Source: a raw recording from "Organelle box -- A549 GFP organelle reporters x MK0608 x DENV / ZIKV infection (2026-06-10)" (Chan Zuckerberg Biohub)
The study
Live A549 human lung adenocarcinoma cells carry one GFP organelle marker and one mCherry virus reporter. Wells combine infection (dengue or Zika) or none with MK-0608, an inhibitor of viral genome replication, or its solvent DMSO.

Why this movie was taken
It is one of 16 fields of the dengue-infected, DMSO (vehicle) well with the endoplasmic reticulum marker; uninfected and MK-0608 wells are the comparisons. It was not chosen for what it shows. Top left: GFP-SEC61B (endoplasmic reticulum). Top right: label-free phase, one plane. Bottom left: mCherry pAL40, a dengue infection sensor; from general knowledge, not the record, such sensors are anchored in the endoplasmic reticulum and move into the nucleus once cut by the viral protease. Bottom right: merge, GFP green, mCherry magenta. Spinning-disk confocal; 0.352 µm per pixel. Four frames, at 0, 6, 12 and 18 h after the first; filming began a few hours after virus was added, dose not given. GFP is a maximum projection that may not span whole cells. Fluorescence is shown at gamma 0.7 with fixed contrast and can saturate; there is no bleaching, drift or focus correction. Cells can move, divide or detach between frames.

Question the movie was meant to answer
Do the distributions of the endoplasmic reticulum marker and the dengue sensor change over 18 h in infected, vehicle-treated cells, and if so when and in which cells?

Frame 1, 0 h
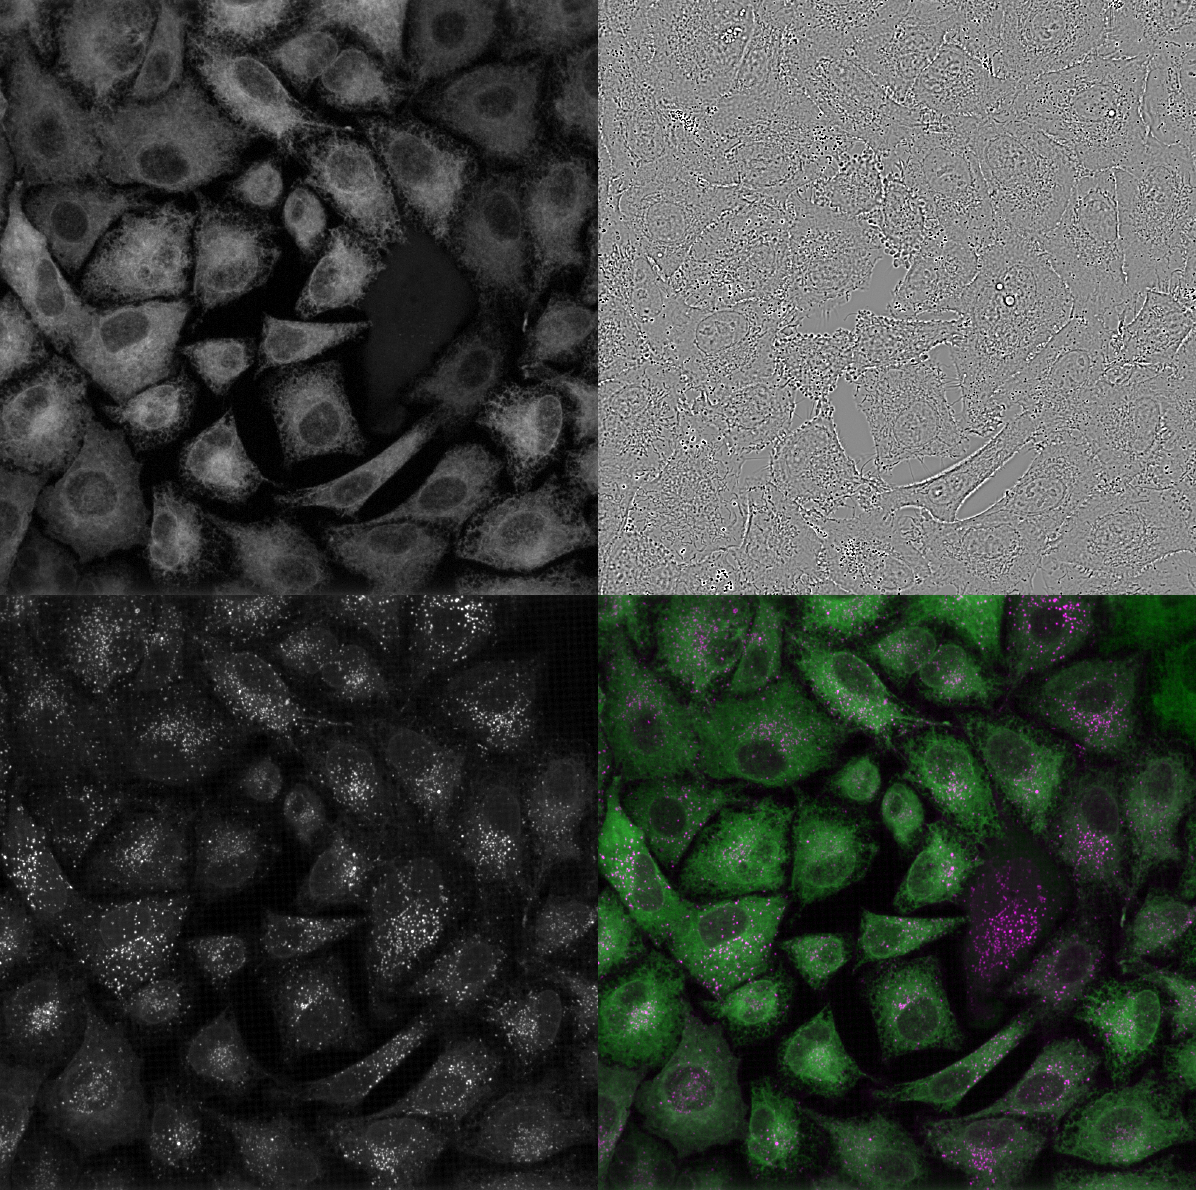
These A549 cells are lung epithelial cells whose endoplasmic reticulum (ER) is the organelle dengue takes over. SEC61B, a subunit of the translocon that threads new proteins into the ER, marks that membrane. In other work, dengue RNA is translated at the ER, the viral protease cuts the polyprotein on its cytosolic side, and replication then remodels the membrane into vesicle packets. The sensor should report that protease: intact, it stays on the ER; cut, its mCherry part moves into the nucleus. With only DMSO present, replication is free to proceed.

At this first time point the cells look largely uncommitted. SEC61B outlines nuclear envelopes and spreads as a continuous network, lacy at thin cell margins and denser near the nucleus, with no obvious collapsed or clumped ER. The sensor shows a faint cytoplasmic haze plus many puncta, often clustered beside the nucleus, and no nucleus is clearly filled. The puncta are probably lysosomes holding acid-resistant mCherry, or sensor aggregates, rather than viral replication sites. One large cell nearly lacks SEC61B yet has abundant puncta; it probably lost or silenced the GFP marker, so its ER cannot be judged. Absence of nuclear sensor means little cleavage so far, not absence of infection.

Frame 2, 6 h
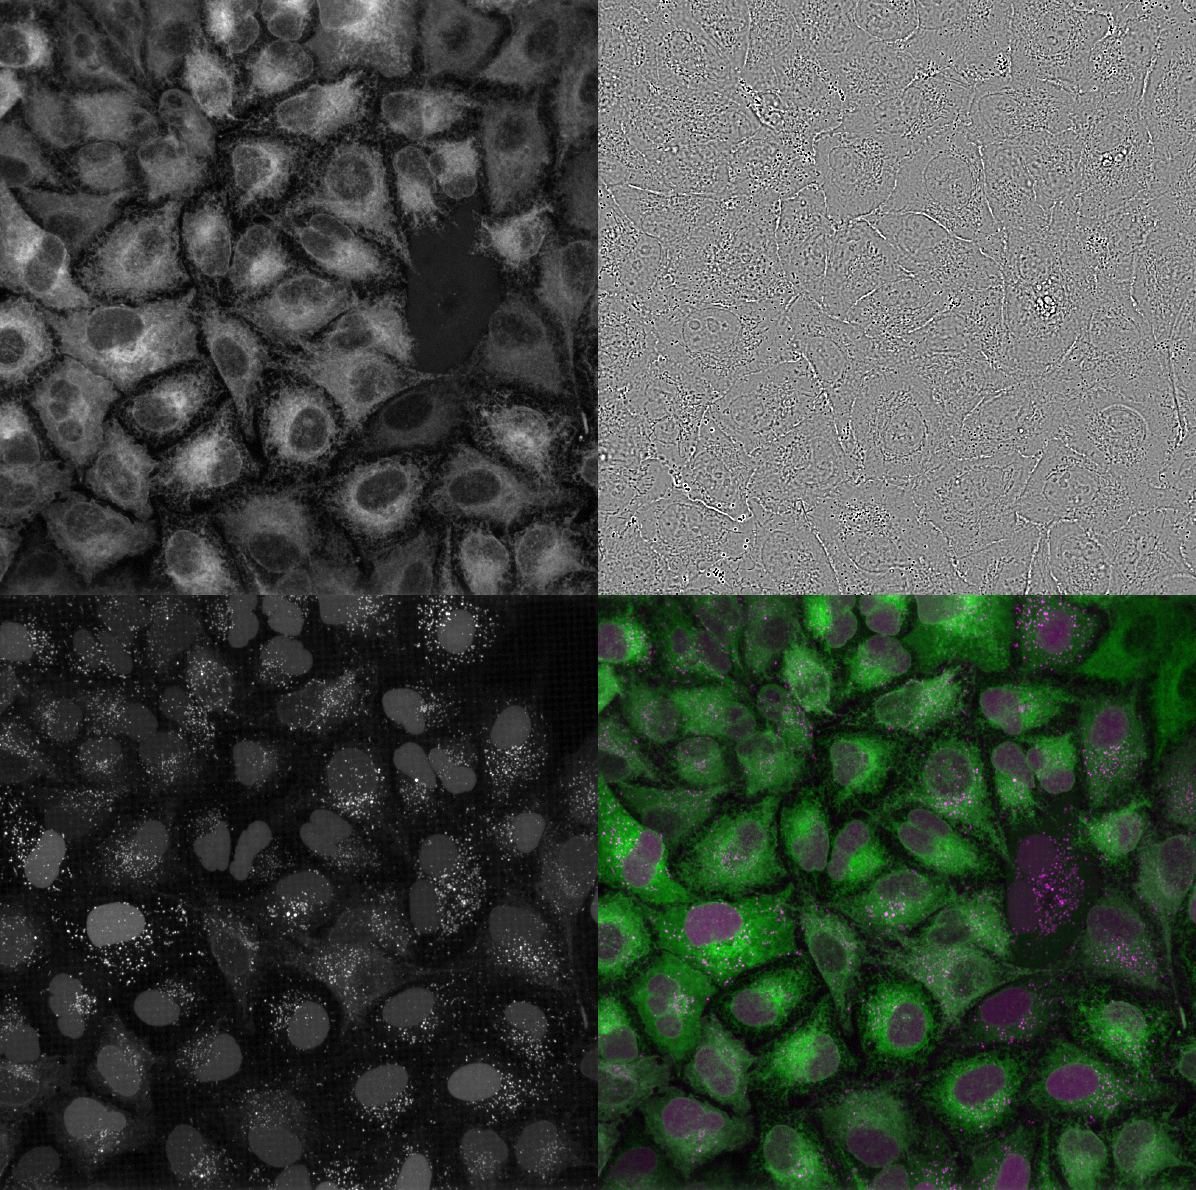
Viral protease is now probably active in most cells: the sensor's mCherry fills many nuclei that were dark at 0 h, as expected if it is cut from the ER and imported. Dengue RNA has therefore probably been translated across much of the field. Uninfected DMSO cells keep unfilled nuclei at this time, so spontaneous cleavage is an unlikely explanation. Nuclear signal varies widely, and a few cells, including a narrow central one, still have no clearly filled nucleus. Infection timing, protease level and sensor expression could all contribute. Puncta persist beside filled nuclei, so they are probably not the readily cleaved pool. The SEC61B-poor cell also gains nuclear sensor.

The ER has changed much less. In several cells SEC61B is denser on one side of the nucleus, sometimes beside an indented nucleus, while a lacy peripheral network remains. A few of these gatherings are compact enough to be early viral remodelling, but uninfected cells also show one-sided ER and indented or lobed nuclei, so most of this cannot yet be credited to the virus; the cells have also closed the gaps. Other cells with filled nuclei keep a fairly even ER, suggesting that sensor cleavage can precede obvious ER reorganisation.

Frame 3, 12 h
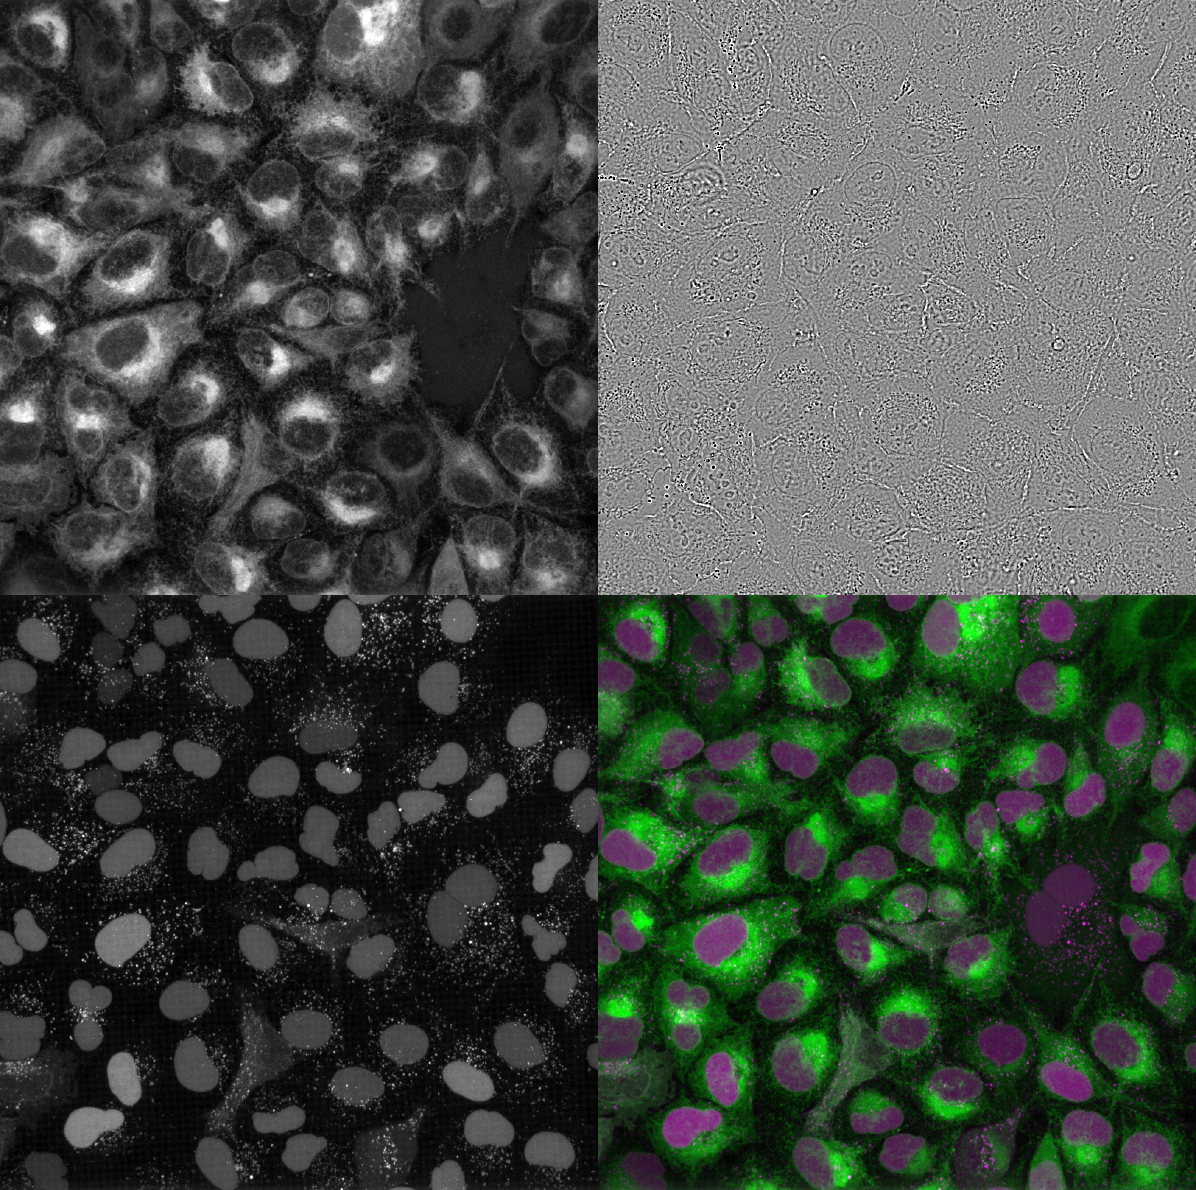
Sensor cleavage has now spread to nearly every cell that expresses the reporter: nuclei are more evenly filled with mCherry, and the cytoplasmic haze has largely cleared, as expected if viral protease is using up the ER-bound pool. The puncta remain, again suggesting a pool the protease does not reach.

The ER has reorganised just as widely. SEC61B has gathered into a dense mass against one side of the nucleus, often within a dent, leaving a thin peripheral lace. This probably reflects viral proteins and replication membranes building up in perinuclear ER, with the mass perhaps deforming the nucleus.

A few cells, including a spindle-shaped one low in the field and a thin central one, keep sensor in the cytoplasm, have dark nuclei and show no ER mass. They are probably uninfected or lagging, and because their neighbours are just as crowded, crowding now looks a weaker explanation. Some filled-nucleus cells still have an even ER, consistent with cleavage coming first.

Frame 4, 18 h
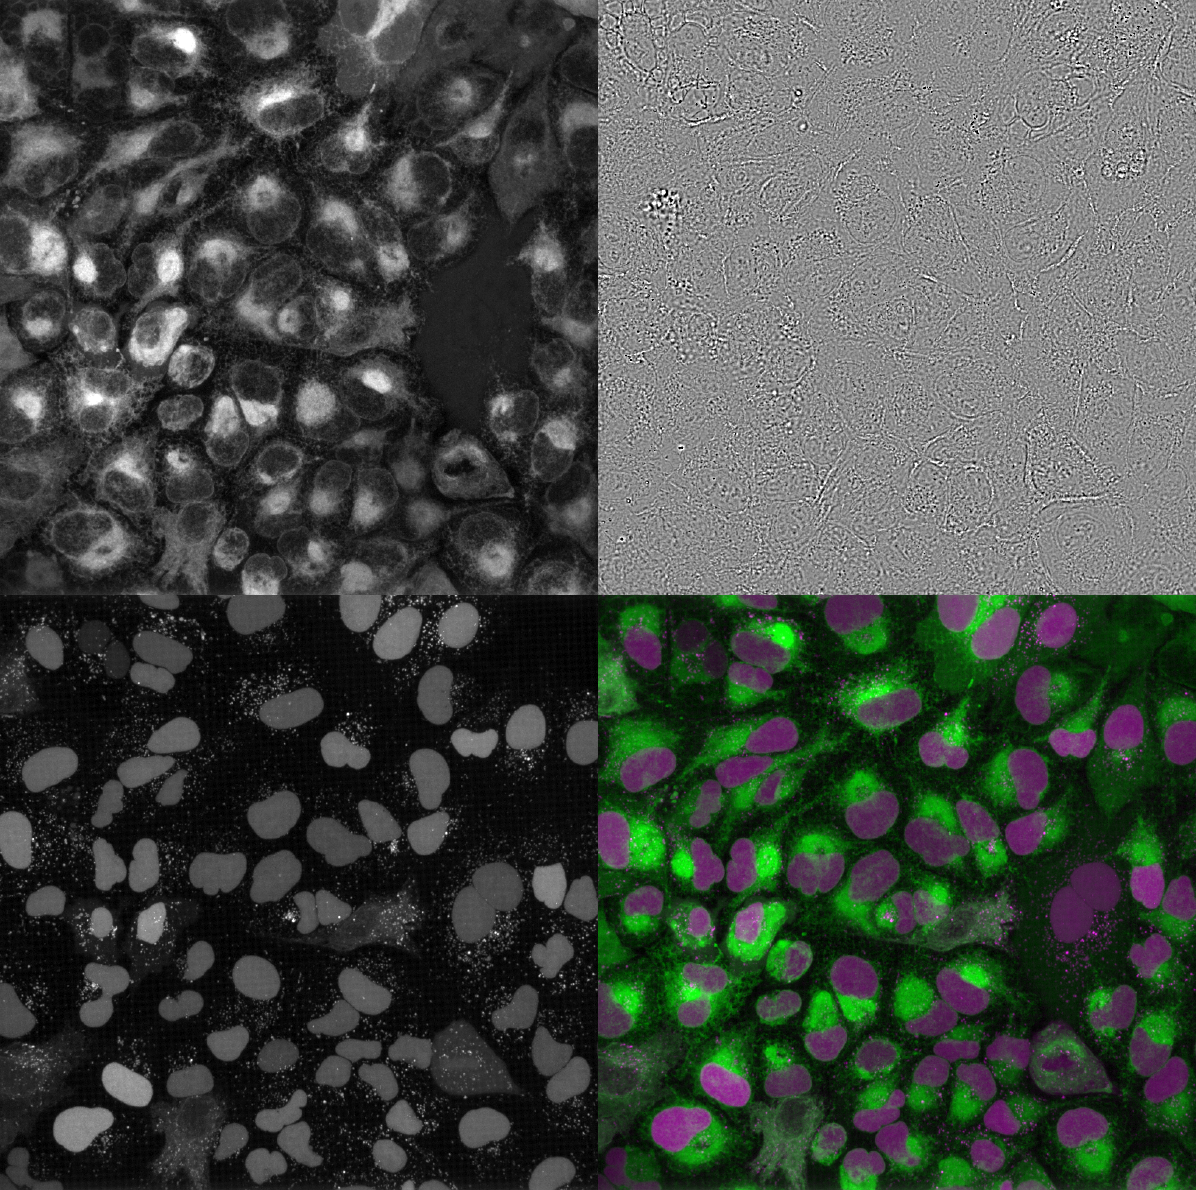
In most infected cells the ER is still being reorganised, although sensor cleavage has largely run its course. Filled nuclei brighten only slightly, whereas SEC61B draws into tighter, rounder masses beside them, some with a paler centre, and the peripheral lace thins. Viral proteins and replication membranes are probably still accumulating there; the paler centres might mark the unlabelled centrosome or Golgi region. The brightest sensor puncta become fewer, as expected if they are degradative stores no longer resupplied with uncut sensor.

Several nuclei are kidney-shaped or lobed around a mass, but lobed nuclei are not clearly commoner than before and also occur in uninfected cells, so pressure from the mass is only one explanation.

A triangular cell is dividing: it has no nuclear outline, its ER is excluded from a plate-like zone where chromosomes would lie, and sensor spreads evenly through it, even over the plate. In uninfected dividing cells sensor is kept off the plate, so this cell probably holds already cleaved mCherry set free when its nuclear envelope opened. Infected cells can therefore probably still enter mitosis, and some small cells may be daughters. One with dense ER around a bright, angular nucleus has faint sensor in its cytoplasm, perhaps cytopathic stress; death is not shown.

A few cells, including the thin central one, still have cytoplasmic sensor, unfilled nuclei and no compact ER mass. Uninfected cells look the same in these respects, strengthening the link to infection.

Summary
Dengue translates its genome at the ER, where its protease works and its replication membranes form. SEC61B follows that ER; the sensor should release mCherry into the nucleus when the protease cuts it. At 0 h SEC61B formed a spread network, and the sensor lay in cytoplasmic haze and puncta with no clearly filled nuclei. By 6 h many nuclei had filled to varying degrees, while the ER had changed little beyond the one-sided spread that uninfected cells also show. By 12 h nearly all sensor-expressing cells had filled nuclei, and most had a dense ER mass on one side of the nucleus, often in a dent. By 18 h nuclear sensor was only slightly brighter, the masses were tighter and rounder, and one cell with probably cleaved sensor was in mitosis. A few cells kept cytoplasmic sensor and a spread ER. The sequence fits protease activity early, followed by accumulation of viral proteins and membranes that probably reshapes the ER; other work also finds dengue replication concentrated in perinuclear ER (PMC10754076). No cell death was shown.

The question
Both distributions change, in most cells. The sensor enters nuclei mainly between 0 and 6 h and reaches nearly all reporter cells by 12 h. Dense ER masses form mainly between 6 and 12 h and compact further by 18 h. At 12 and 18 h, non-dividing cells with cytoplasmic sensor lack the mass, whereas some filled-nucleus cells still have an even ER. The SEC61B-poor cell fills its nuclei, but its ER cannot be judged. Two uninfected DMSO fields show neither change through 18 h, which supports dengue as the cause. In two infected MK-0608 fields nuclei still fill, but mostly at 12 to 18 h, and few dense ER masses form. The inhibitor thus delays cleavage, and cleavage alone does not bring the ER mass, though a mass might follow later. Six-hour gaps hide onset and make tracking uncertain, and these fields are few.

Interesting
1. The nucleus is often dented or lobed where ER accumulates. The mass may press on it, the cytoskeleton may reshape both, or the ER may fill existing dents: lobed nuclei also occur in uninfected cells and in MK-0608 cells without a mass. The association is visible, the cause is not. In Zika-infected cells replication compartments move toward the nucleus without microtubules or actin (PMC10754076). Image lamin and ER every few minutes, and test whether dents follow the mass.

2. A few cells keep cytoplasmic sensor among converted neighbours through 18 h. They may have escaped infection, resisted it through interferon signalling, or be lagging. The pattern is fairly certain, but whether the same cells persist is less so. Stain for viral RNA, NS3 and an interferon-stimulated protein, and repeat with JAK inhibition.

3. Infected cells probably still divide. At 18 h one cell has an ER-free chromosome plate and sensor spread evenly through it, unlike uninfected mitotic cells, and more nuclei occupy the field, including small close pairs with filled nuclei. The mitosis is fairly certain; its infection is inferred from the sensor, and immigration or binucleate cells could add nuclei. Track a chromatin marker at short intervals and compare division rate and outcome with uninfected cells.

